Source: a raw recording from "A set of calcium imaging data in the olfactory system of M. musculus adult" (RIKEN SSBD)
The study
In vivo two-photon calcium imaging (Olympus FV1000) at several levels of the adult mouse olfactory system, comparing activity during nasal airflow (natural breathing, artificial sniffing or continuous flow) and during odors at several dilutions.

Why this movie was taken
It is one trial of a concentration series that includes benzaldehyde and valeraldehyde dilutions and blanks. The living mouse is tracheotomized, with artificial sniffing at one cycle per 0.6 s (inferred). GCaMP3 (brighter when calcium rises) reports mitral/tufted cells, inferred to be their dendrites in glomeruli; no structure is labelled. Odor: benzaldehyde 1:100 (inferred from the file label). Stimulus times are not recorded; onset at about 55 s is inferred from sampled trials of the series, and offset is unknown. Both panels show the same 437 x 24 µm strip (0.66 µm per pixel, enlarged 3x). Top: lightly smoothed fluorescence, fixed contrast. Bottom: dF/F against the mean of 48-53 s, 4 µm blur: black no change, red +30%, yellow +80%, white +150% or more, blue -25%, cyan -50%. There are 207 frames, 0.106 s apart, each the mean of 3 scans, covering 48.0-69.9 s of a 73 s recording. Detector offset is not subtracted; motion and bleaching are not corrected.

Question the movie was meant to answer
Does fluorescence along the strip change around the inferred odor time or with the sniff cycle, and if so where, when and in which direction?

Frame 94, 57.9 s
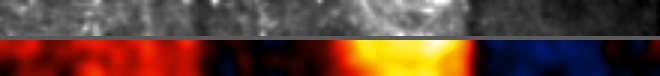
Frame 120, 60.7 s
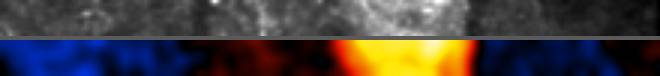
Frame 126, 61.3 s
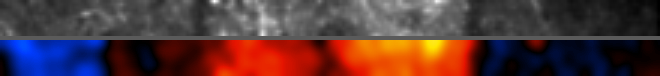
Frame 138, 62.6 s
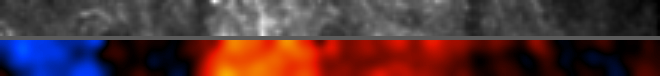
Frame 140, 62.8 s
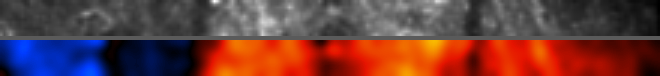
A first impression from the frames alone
Output beyond the far gap is suppressed during strong odor, then gives a rising and falling train of sniff bursts afterwards. Seen: one burst of about 30% at 55.8 s, then 5-8% below baseline without sniff bursts until about 62 s. Bursts then come about every 0.6 s and grow (about +32% at 62.9 s, +50% at 63.4 s, +54% at 64.1 s, about +55% to 65.2 s) before shrinking to +20% at 68.2 s and +6% at 69.5 s. Inference: a bell-shaped envelope after odor is what a non-monotonic concentration response would give as residual benzaldehyde clears, with excitation at an intermediate level and suppression at a high one. The notes record more activity here during weaker odor, which fits. Decaying inhibition combined with decaying odor drive, or a rebound, could look the same.

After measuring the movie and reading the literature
Strong odor silences a glomerulus until it fades
In one spot of one mouse's olfactory bulb, strong benzaldehyde silences the output, and seconds after the odor seems to stop the spot fires a swelling and fading train of sniff-timed bursts that comes later and lasts longer the stronger the odor was; lingering odor passing through a middle strength would explain it but was not measured.

What is missing comes first: there is no odor trace, no recorded offset, no sensory-axon imaging, and one trial per condition in one region of one mouse, in descending dose order. The cause is therefore inferred.

The region beyond the far gap (R5), inferred to be mitral/tufted dendrites of a glomerulus, behaves as the first reader described. At benzaldehyde 1:100 it gives one burst at 55.8 s, falls slightly below baseline and loses its sniff modulation until about 62 s. It then produces 13 sniff-spaced bursts that grow, plateau at 64-65 s and fade by 69.5 s. Decoded colours match the reader's numbers; removing the display floor and gamma doubles the sizes without changing the shape. Motion, repeated frames and sampling beats do not explain it.

The effect is dose-ordered in 3 of 3 benzaldehyde trials. At 1:900 R5 bursts throughout odor, jumps once near the inferred offset (about 61.2 s), then stops. At 1:300 it bursts early, dwindles, then bursts again from 61.6 to 65 s. At 1:100 it is almost silent during odor and its after-train is latest and longest. Late-odor burst sizes are 0.46, 0.21 and 0.05. The single valeraldehyde trial, which drives the neighbouring glomerulus about as strongly, gives neither bursts nor an after-train; nor does the blank.

The simplest account is a window: output peaks at an intermediate level, is silenced above it, and clearing odor sweeps back through. A bell-shaped window with one shared clearance curve explains 94-97% of the after-odor variance; a monotonic response explains 79-84%. But a rebound whose delay and width scale with dose reaches 89-95%. Leaving out 1:900 breaks the window model in one of two amplitude measures (R2 -1.07), and its in-odor predictions swing with the assumed offset. Lateral inhibition falling faster than drive also remains open and may be the window's mechanism. I put the window at about 55%.

After-odor bursts peak 0.2-0.25 s earlier in the sniff than in-odor bursts in the 2 doses where both exist. Reference regions also advance, by a smaller 7-60 degrees against 123-154. Bursts drift earlier, not later, as the 1:100 train fades, which a simple latency code does not predict.

The source paper was not found (a check gives no text). The nearest paper opened, PMC11908152, already shows that non-monotonic mitral/tufted glomeruli are common, with benzaldehyde among the odors; OFF responses are known in juxtaglomerular cells (PMC3578271). What is left as possibly new is the sniff-resolved after-train whose delay and length grow with dose. I class it as a new case of a known kind.

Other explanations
1. Offset rebound without residual odor, with delay and width set by dose (about 20%). For: with dose-scaled timing it fits nearly as well (R2 0.892 by peak-to-trough, 0.953 by sniff-frequency amplitude) and survives leaving out 1:900 better (0.76) by the latter measure; OFF cells are known (PMC3578271). Against: worse AIC in both measures and no reason for in-odor silence; at 1:900 an immediate boost without preceding suppression; valeraldehyde damps R5 sniff modulation (0.10 to 0.04) without rebound. A train of fixed timing fits worse (0.63).
2. Decaying lateral inhibition with decaying odor drive, not a fixed function of concentration (about 18%). For: R4 and R1 are strongly excited, and R4 falls as the R5 train rises. Against R4 alone: R5-versus-R4 curves do not collapse across doses, and R4 is about as strong in valeraldehyde. Unseen glomeruli could be the source.
3. Receptor adaptation then recovery as odor falls (about 5%). For: bursts decline during odor in 3 of 3 doses. Against: near-instant recovery at 1:900.
4. Motion, bleaching, repeated frames, spill-over, averaging (about 2%). Against: checks. Trial order (descending dose) is not excluded as a contributor.

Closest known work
PMC11908152 (opened), the nearest: mitral/tufted glomeruli in awake mice; 39% of categorized glomeruli (362) rise then fall with concentration, benzaldehyde among the odors, attributed to lateral inhibition and high-affinity input. Same: non-monotonic, odor-specific M/T dose response. Differs, and left as new: a sniff-resolved after-odor train whose delay and length grow with dose; the passages read measure amplitude during odor only.
PMC3578271 (opened): juxtaglomerular neurons with OFF responses time-locked to odor end. Same: offset excitation. Differs: juxtaglomerular cells; no dose-dependent delay in the passages read.
PMC5890244 (opened): sister M/T cells of one glomerulus give diverse concentration-dependent excitation and inhibition. Differs: no clearance sweep in the passages read.
PMC8059884 (opened): glutamate input with transient, prolonged and facilitating time courses. Differs: no delayed post-odor train in the passages read.
PMC6666444 (Lecoq 2009): not in the open collection; a lead only.

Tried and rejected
R4 mean as an odor gauge: no collapse across doses. Exponential clearance: poorer fit. Fixed-time offset train: R2 0.63. Monotonic response to falling odor: R2 0.79 and wrong about in-odor silence. Back-extrapolation to full dose as strong proof: withdrawn, because it swings with the assumed offset. Phase as evidence of falling concentration: bursts drift earlier through the 1:100 train (185 to 159 degrees), not later as a simple latency code suggests; unexplained and against a simple reading. R4 phase advances 129-172 degrees in 3 trials (1:100, 1:300, valeraldehyde) but its after-odor rhythm at 1:900 is too small to measure (nominally +51 to +98, amplitude 0.01 or less). Two late searches were refused for quota, so literature on odor after-images and nasal clearance was not checked.

